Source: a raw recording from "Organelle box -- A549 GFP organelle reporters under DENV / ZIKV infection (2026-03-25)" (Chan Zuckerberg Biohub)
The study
Live A549 human lung adenocarcinoma cells, each well carrying one GFP-tagged organelle marker (NPM1, H2BC21, ACTB, SLC3A2 or G3BP1), were imaged in 3D every 6 h on a spinning-disk confocal, in two uninfected control wells, a dengue-infected well and a Zika-infected well.

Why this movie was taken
It is one of 9 G3BP1 fields from the Zika well (D5), part of a collection following organelle markers during infection; it was not chosen for what it shows and may be uneventful. Left panel: GFP-tagged G3BP1, a marker for stress granules, as the archive's maximum projection, which may not span the cells' whole depth; shown at gamma 0.7 with fixed contrast, so the brightest parts can saturate. Right panel: label-free phase of the same field, one plane, reconstructed from brightfield. 0.353 µm per pixel. Only 4 frames, at 0, 6, 12 and 18 h after the first; filming began a few hours after virus was added (exact delay and dose not given). No channel reports which cells are infected. Cells can move, divide or detach unseen between frames. No correction for bleaching, drift or focus was added.

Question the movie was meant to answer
Do the distribution and brightness of G3BP1, and the shape and number of cells, change over 18 h in the Zika-infected well, and if so in which cells and when?

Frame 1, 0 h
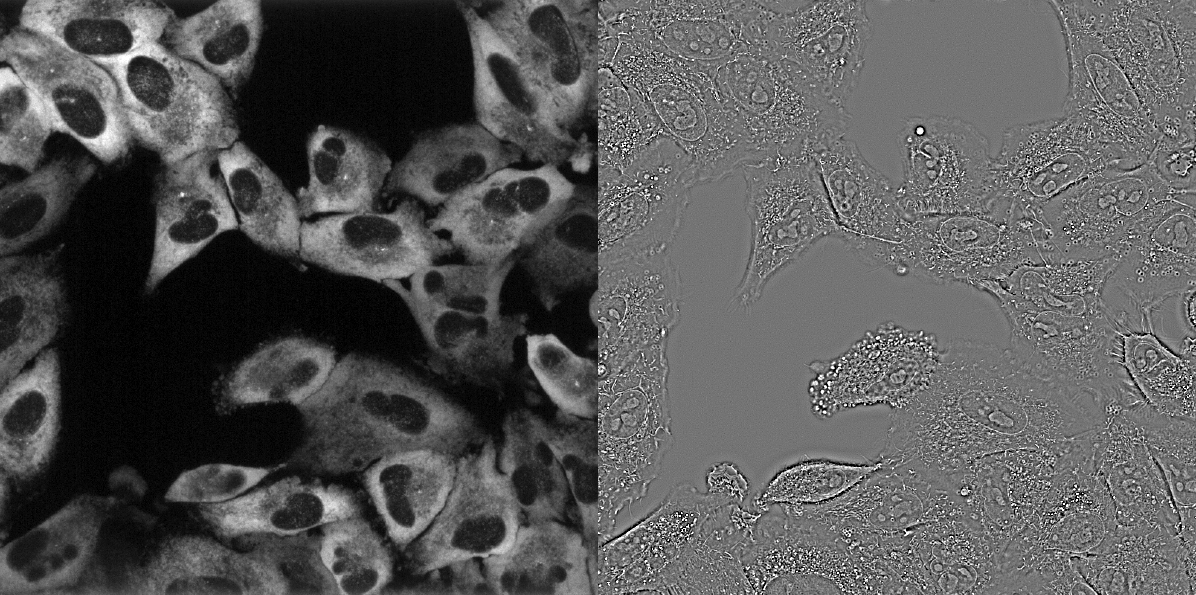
These A549 lung epithelial cells carry GFP-tagged G3BP1, an RNA-binding protein that is normally spread through the cytosol. When stress stalls translation, often through eIF2α phosphorylation, untranslated mRNA is released and G3BP1 condenses with it into stress granules. Zika replicates its RNA on ER membranes, and its double-stranded RNA can activate PKR. In other work, however, Zika suppresses stress granule assembly and uses G3BP1 to support its own replication (PMC6613768), so infection need not produce granules. The film asks whether G3BP1 redistributes and whether cells survive.

At this point, a few hours after virus addition, the cells look largely unstressed by this measure: G3BP1 is diffuse in the cytoplasm and largely excluded from nuclei. The wedge-shaped cell bordering the central gap and several others each hold one or a few tiny foci beside the nucleus. Cells in the uninfected wells have the same single juxtanuclear spots, so these are probably a baseline feature and not a stress response. Brightness differs between cells, probably reflecting expression and thickness. Most cells are spread and in contact, with open substrate between groups. One cell at the gap has a heavily granular, blebbed surface in phase, suggesting damage or weak attachment. Several nuclei are lobed or divided, as some also are in the uninfected wells, so nuclear lobing alone is no sign of Zika here.

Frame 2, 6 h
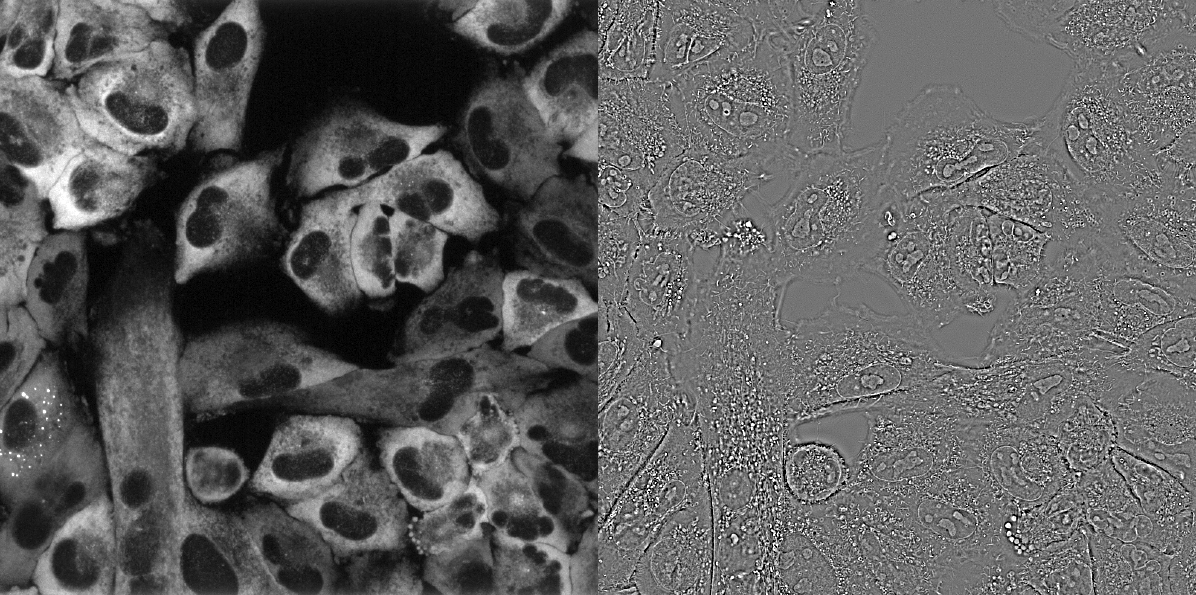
One cell at the left edge now has a clear G3BP1 condensation response: some 20 to 30 compact, bright foci lie scattered through its cytoplasm, while some protein stays diffuse. Stalled translation, with released mRNA gathering G3BP1 into stress granules, would produce this. However, in A549 cells double-stranded RNA can also activate RNase L, which makes smaller, rounder G3BP1 bodies without needing PKR (PMC7008361), and G3BP1 alone cannot tell the two apart. Viral double-stranded RNA could explain why only this cell responds, but so could another stress. Its diffuse G3BP1 lies within the range of its neighbours', which argues against simple overexpression. Nearly all other cells keep G3BP1 diffuse, so they are either uninfected, not yet stressed, or infected with granule assembly suppressed. A few cells in the lower group with divided nuclei have a soft, faint G3BP1 brightening beside the nucleus.

The sheet is still motile: cells have spread into much of the central gap, including a long, strap-like cell, and cell-free area has fallen from roughly a third of the field to a fifth, so there is no general loss of cells. A cell with a similarly lobed nucleus, probably the earlier wedge-shaped one, lacks the bright focus. The earlier blebbed cell may be the flat, smooth-edged cell that now borders a similar dim neighbour, which would mean it recovered, but the match is uncertain. One rounded cell and a few blebbing cells near the lower group may be dividing, detaching or damaged.

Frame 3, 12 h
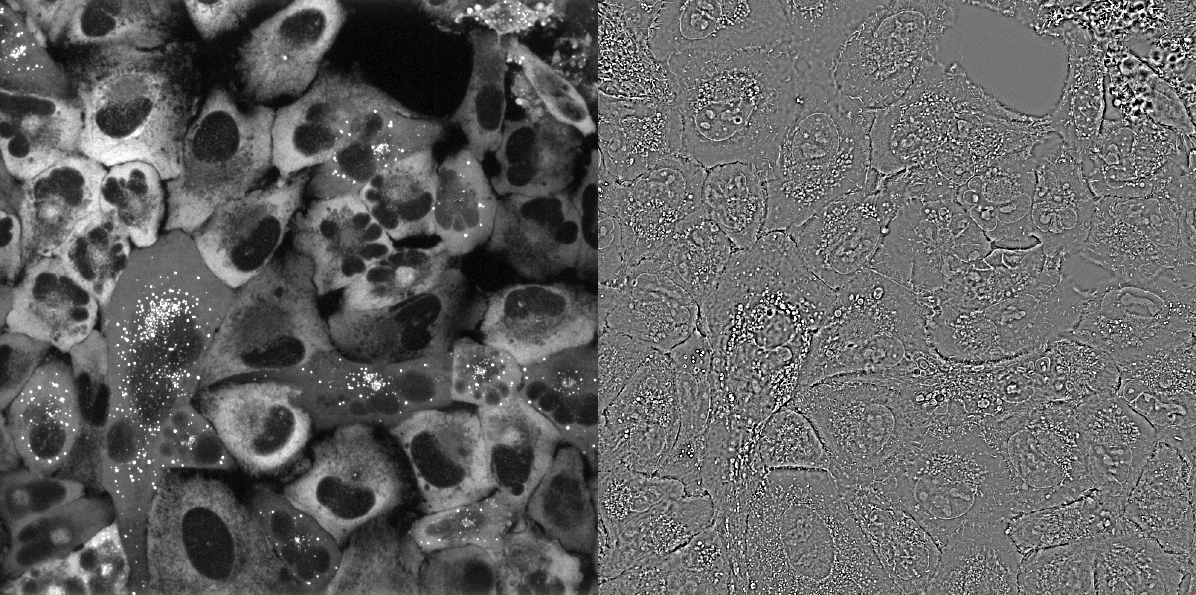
G3BP1 condensation has spread from one cell to roughly ten, scattered among neighbours that keep G3BP1 diffuse. The uninfected wells show no such many-focus cells at this time, so the response goes with the infected well, although these cells are not thereby shown to be infected. The largest response is in a big cell where the strap-like one lay, probably the same cell: about 200 resolvable foci crowd around its nuclei, and phase shows coarse, vacuole-like bodies there. Its diffuse G3BP1 is dim, as it already was at 6 h, so high expression does not explain the foci. The left-edge responder probably still holds about 30 foci, suggesting sustained or repeated stress. A cell-by-cell rise fits infection progressing at different rates, through PKR or RNase L, but other stresses remain possible.

Many cells now have nuclei that are deeply lobed or split into several parts around juxtanuclear cytoplasm. This occurs in cells without foci and also in at least half of the cells with them, where the smallest foci often cluster amid the nuclear lobes. Several focus-free cells instead hold a soft, rounded G3BP1 patch in the same place, up to about 7 µm wide, and a cell at the lower left edge has brighter clumps. In other work, Zika gathers ER into a compartment beside the nucleus, around the centrosome, and bends the nucleus (PMC8699624), so some of these cells may be infected, though abnormal division could also lobe nuclei.

Cells have nearly closed the central gap, while damaged, blebbing cells at the upper right suggest local death.

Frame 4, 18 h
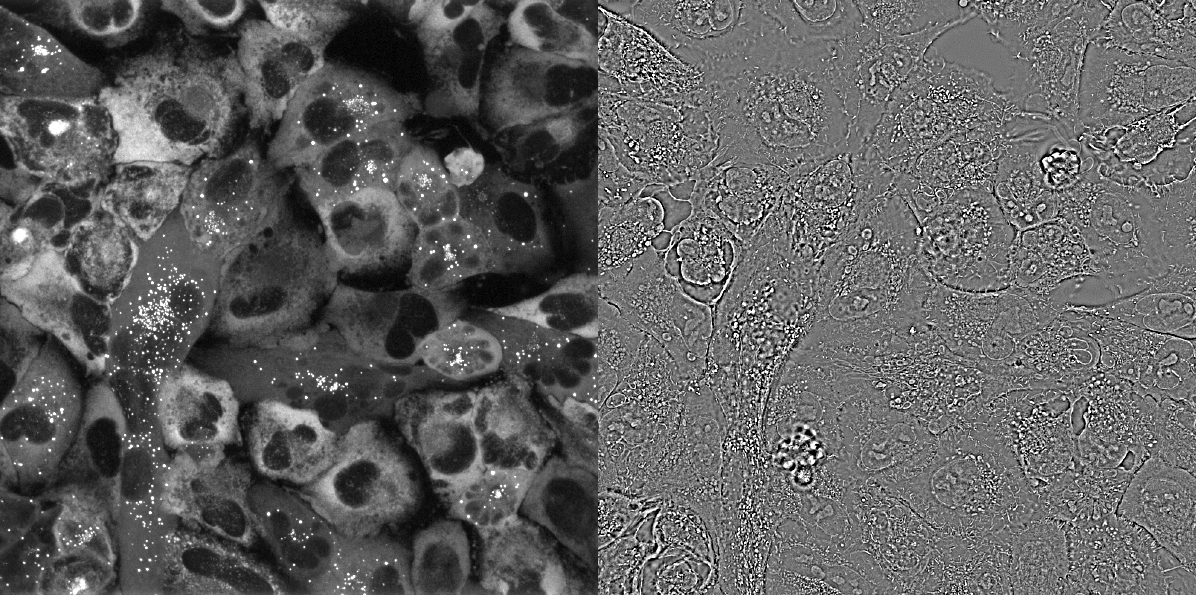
G3BP1 condensation has spread further: foci now fill several more cells around the former central gap, bringing the total to about sixteen. One cell beside the large strap-like responder, probably diffuse at 12 h, now has a juxtanuclear cluster and roughly half its earlier surrounding G3BP1, though that dimming exceeds what a few foci obviously sequester. The strap-like cell still carries about 200 foci, much as at 12 h, so they persist or re-form without rapid death. The uninfected wells still lack many-focus cells at this time.

A different change appears in the left-hand group with lobed nuclei. In two cells, G3BP1 has gathered into one large, irregular mass, its brightest part 4 to 5 µm across, beside the nucleus, where similar cells showed only a soft patch at 12 h; a third mass lies at the lower left edge, where clumps were already bright. In other A549 cells, Zika drives replication vesicles and misfolded protein into an aggresome at the microtubule-organizing centre (PMC13288479), which would fit this place. Reports disagree on whether G3BP1 joins replication sites (PMC6613768, PMC10830107), and dying cytoplasm is another possibility. Neighbouring cells lose their even G3BP1 haze and become mottled; one has rounded, and clear gaps have opened beside cells there and in the lower right group.

Two compact clusters of vesicles in phase resemble apoptotic remnants. The sheet remains mostly intact, so damage is still local. Zika infection is the likeliest driver given the uninfected wells, but no marker shows which of these cells are infected.

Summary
G3BP1 is a cytosolic RNA-binding protein that condenses with untranslated mRNA into stress granules when translation initiation stalls; in A549 cells it also enters smaller bodies made when RNase L degrades mRNA (PMC7008361). At 0 h these cells kept nearly all of it diffuse, with only the tiny juxtanuclear spots also seen in uninfected wells. By 6 h one cell at the left edge had 20 to 30 foci. By 12 h roughly ten cells had foci, including the large strap-like cell with about 200, while adjacent cells stayed diffuse. By 18 h about sixteen cells had them, and the strap-like cell still held its foci, so they persist or re-form without quick death.

Deeply lobed or divided nuclei became common by 12 h in cells with and without foci. Several focus-free cells held a soft juxtanuclear G3BP1 patch at 12 h, and at 18 h two cells in the left-hand group held a large, bright mass there, with mottled, retracting neighbours. Spreading cells nearly closed the gap between 0 and 12 h, with only local damage and apoptosis-like remnants. A staggered response, found in the Zika well and not in the uninfected fields, fits asynchronous infection acting through PKR or RNase L, but the movie does not identify the sensor.

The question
Largely answered for the field, not for individual infected cells. G3BP1 distribution clearly changes: one responding cell at 6 h, about ten at 12 h and about sixteen at 18 h, with many cells diffuse throughout. Two other Zika fields show the same rise, while three fields from the two uninfected wells show no such many-focus cells, so ordinary culture and imaging do not explain it; with only one infected well, a well effect cannot be excluded. Brightness changes little overall: median G3BP1 over the cells ends about 8% below its start here and 19% below in the other two Zika fields, against changes of -2 to +12% in the uninfected fields. Focus-bearing cells often have dim diffuse G3BP1, but the strap-like cell was already dim before its foci appeared. Cell shape changes too, through spreading, more lobed nuclei, and late rounding, retraction or blebbing in a few cells. The field shows no net cell loss: cell-free area falls from about 34% to 8%, although division and migration cannot be separated at 6 h intervals. Whether each responder is infected is unanswered without an infection marker.

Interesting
1. Lobed nuclei and G3BP1 foci overlap: at 12 h at least half of the focus-bearing cells have lobed or multiple nuclei, and many lobed cells have no foci. Lobing also occurs in uninfected wells, so it may be partly baseline and partly Zika's juxtanuclear compartment bending the nucleus (PMC8699624). Confidence in the overlap is high, in the cause low. Staining for viral envelope and double-stranded RNA after imaging would show whether lobed cells without foci are infected with granules suppressed.

2. G3BP1 forms large juxtanuclear masses in two cells of the left-hand group and one at the lower left edge at 18 h, unlike the small dispersed foci. Zika-infected A549 cells can form aggresomes at the microtubule-organizing centre (PMC13288479), making this a strong candidate beside replication-site recruitment or fused granules. The pattern is clear, its identity uncertain. NS3, ubiquitin, poly(A) RNA and vimentin co-staining, plus cycloheximide, which dissolves ordinary stress granules, would distinguish them.

3. The foci are small, round and numerous, which fits RNase L bodies as well as stress granules; about 10% of Zika-infected A549 cells formed stress granules with phosphorylated eIF2α in one study (PMC10830107). The strap-like cell's focus number and spread are nearly the same at 12 and 18 h, so there is no visible recovery. Confidence in the persistence is high, in the identity low. PKR-knockout and RNase L-knockout cells, with phospho-eIF2α and TIA1 staining, would decide.

